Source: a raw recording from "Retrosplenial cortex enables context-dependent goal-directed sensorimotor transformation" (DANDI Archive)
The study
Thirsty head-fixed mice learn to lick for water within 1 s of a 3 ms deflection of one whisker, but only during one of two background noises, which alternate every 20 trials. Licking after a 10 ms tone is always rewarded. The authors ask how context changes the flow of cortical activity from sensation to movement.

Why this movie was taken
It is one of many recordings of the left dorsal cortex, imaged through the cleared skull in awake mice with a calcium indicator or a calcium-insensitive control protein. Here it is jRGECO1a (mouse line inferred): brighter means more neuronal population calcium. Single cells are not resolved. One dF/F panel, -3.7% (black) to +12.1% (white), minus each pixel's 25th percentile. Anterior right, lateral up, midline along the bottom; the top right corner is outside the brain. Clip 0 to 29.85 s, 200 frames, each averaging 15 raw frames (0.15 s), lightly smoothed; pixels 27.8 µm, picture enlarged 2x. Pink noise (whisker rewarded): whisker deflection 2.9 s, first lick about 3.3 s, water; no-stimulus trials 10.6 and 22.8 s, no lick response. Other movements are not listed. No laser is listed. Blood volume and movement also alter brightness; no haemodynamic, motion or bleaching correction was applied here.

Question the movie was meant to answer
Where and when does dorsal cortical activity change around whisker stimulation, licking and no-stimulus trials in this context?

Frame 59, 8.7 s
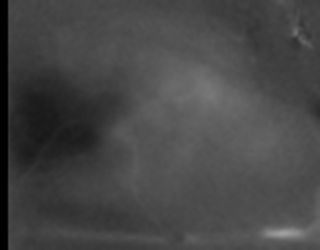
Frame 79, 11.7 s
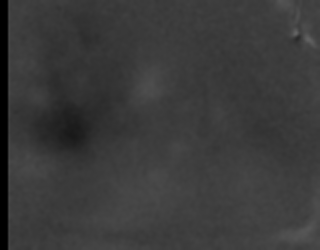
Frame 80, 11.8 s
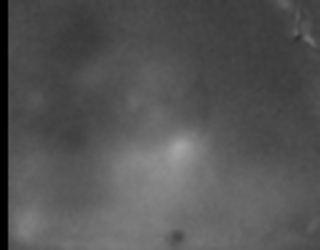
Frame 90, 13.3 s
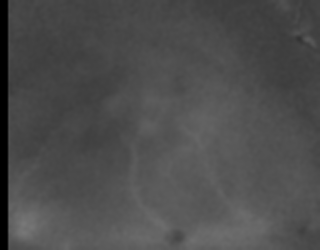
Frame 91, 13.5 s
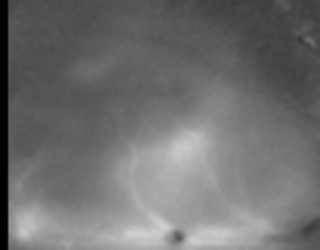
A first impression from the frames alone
A visual-cortex trough at the same site immediately precedes the burst after both no-stimulus trials. At 11.3-11.7 s and again at 23.7 s a small round trough sits at nearly the same visual-cortex site. In the next 0.15 s frame (11.8 and 23.9 s) the medial burst starts and the trough largely refills. Both bursts come 1.1-1.2 s after a no-stimulus trial began, just after a 1 s response window would have ended. The notes treat the troughs as spontaneous and the shared delay as a guess, and do not join them into one sequence. A weaker, less compact posterior dip also precedes the hit burst (about 2.4-2.5 s). Inference: the mouse may time the end of the window, may notice an unlisted trial-end cue, or may pass through a brief local silence before arousal. Two cases could be chance, and troughs at 8.7 and 26.3 s had no such burst.

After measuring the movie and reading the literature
Brief visual-cortex dips before two bursts: probably coincidence
In one mouse, a small patch of probable visual cortex dimmed just before a burst of activity in body-movement cortex about one second after each of two no-stimulus trials, but the patch dimmed six times in the clip and only two of six bursts followed a dip, so the pairing is most likely chance.

The decisive test, aligning every no-stimulus trial of the session with body video, could not be run. What follows rests on two trials in one clip.

Cortex in an awake mouse is never still, and this movie shows two ongoing behaviours of it. One is a compact patch of posterior, probably visual, cortex that falls quiet for a few tenths of a second. The other is a burst over medial limb-trunk cortex with wide frontal and midline brightening, as an unlisted body movement might give. The first reader joined them: quiet patch, then burst, just over one second after both no-stimulus trials.

The pairing is in the pixels, in 2 of 2 trials. The patch lies at nearly the same place at frames 79 and 158-159, and the limb-trunk signal jumps in the next frame. No other place on the map shows a trough before both bursts. The troughs far exceed anything in the one calcium-insensitive clip, so they are probably neural. But they are not twins: the first is deep and lasts about 0.75 s, the second is shallow, lasts two frames and lies in brightening surroundings. The 'refill' is largely a broad rise on top.

The sequence weakens when all events are counted. Here 2 of 6 troughs are followed by a burst and 2 of 6 bursts are preceded by a trough. Pooled with the same mouse's other unlasered movie, 3 of 11 bursts follow a trough against 2.2 expected (p=0.38). Other thresholds, and dropping bursts at whisker times, give p between 0.17 and 0.49, always slightly above expectation. Simulation says a coupling in half of bursts would have been found nine times in ten; one in a third could have been missed.

The timing match is what most favours the claim: few shifted trial pairs hit both bursts in so narrow a window (0.5%), and random pairs share a lag in 4.6%. Those windows were chosen after looking. Delays are 1.25 and 1.05 s, and bursts also come at 13.5, 15.6 and 17.85 s without a trial. A no-stimulus trial gives no stated cue from which to time one second. Elsewhere, the one unlasered calcium no-stimulus trial, in another mouse, shows neither event. A laser trial in this mouse has a dip and recovery at 1.1 s, but the dip is a cortex-wide fall during the laser.

The passages read in the paper use catch trials for false-alarm licking and do not report this. The nearest opened result, a low phase before self-initiated movement, differs in time scale and area. I judge coincidence of two common spontaneous events most likely, about 77%; cause is untested.

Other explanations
1. Mouse times the end of the 1 s window, or waiting is released (about 7%). For: delays of 1.25 and 1.05 s. Against: no-stimulus trials give no stated cue to time from, and intervals are randomised (Methods); absent in the 1 unlasered calcium trial elsewhere, in another mouse.
2. Unlisted trial-start or trial-end cue such as a sound, valve or light (about 8%). For: would explain a delay locked to an uncued trial. Against: none described in the passages read; absent in PB178 and PB197 (1 trial each). Needs the session log.
3. Local silence systematically precedes arousal (about 5%). For: these two events; at threshold -0.7 also 15.6 s here and 11.7 and 15.0 s in PB188's other movie. Against: no significant excess; 4 of 6 troughs here lead to no burst.
4. Blood or motion makes the troughs (about 3%). Against: absent in tdTomato, compact, and changing within 0.15 s; tdTomato is one clip from another mouse whose global SD is about half (0.74 vs 1.31) while local contrast SD is about ten times smaller. No haemodynamic correction was applied, so a vascular part is not excluded.
Processing: 0.15 s averaging can hide the order of trough end and burst start. Subtracting each pixel's 25th percentile shifts each pixel by a constant, so it cannot make a brief trough but does set its apparent sign. Excerpting to 30 s with two no-stimulus trials can produce an apparent coincidence, which is the main worry.

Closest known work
Nearest: PMC9671502 (opened; Mitelut et al. 2022): widefield calcium in mice; an inhibitory phase and variance changes precede self-initiated movement by seconds. Same: a low phase before movement. Differs: seconds, not one frame; limb and motor cortex most informative, visual cortex least; hundreds to thousands of actions.
PMC4686423 (opened; Lewis et al. 2015): thalamic reticular stimulation makes local OFF periods in awake mouse cortex; cites spontaneous local slow waves in low-vigilance wake. Same: brief local silence. Differs: electrical, induced, not tied to trial end.
PMC7332290 (opened): movement- and licking-linked mesoscale activity in limb and frontal cortex; the burst side only.
PMC6510533 (abstract only): ongoing widefield fluctuations during a task.
Left as new: only the two-event pairing with the end of an uncued window, which is not established.

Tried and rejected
Trough-burst coupling at three thresholds with 20,000 circular shifts, with and without whisker-time onsets: no significant excess, with simulated power given. Trial-pair timing by linear and circular shifts and random pairs: 3 of 326, 0.5% and 4.6%; favours the claim, but post hoc and n=2. Site scan: only this cluster precedes both bursts; favours the claim's same-site part. Pre-hit dip as the same event: rejected, diffuse. Laser trial at 16 s as a repeat: looked for and rejected as broad laser-period suppression, though timing resembles the claim. Raw posterior-minimum detector replaced by local contrast, because broad negative episodes shift the minimum. The site detector also fires on relative minima during bright bursts in PB178 and PB185, so trough counts there are upper estimates.

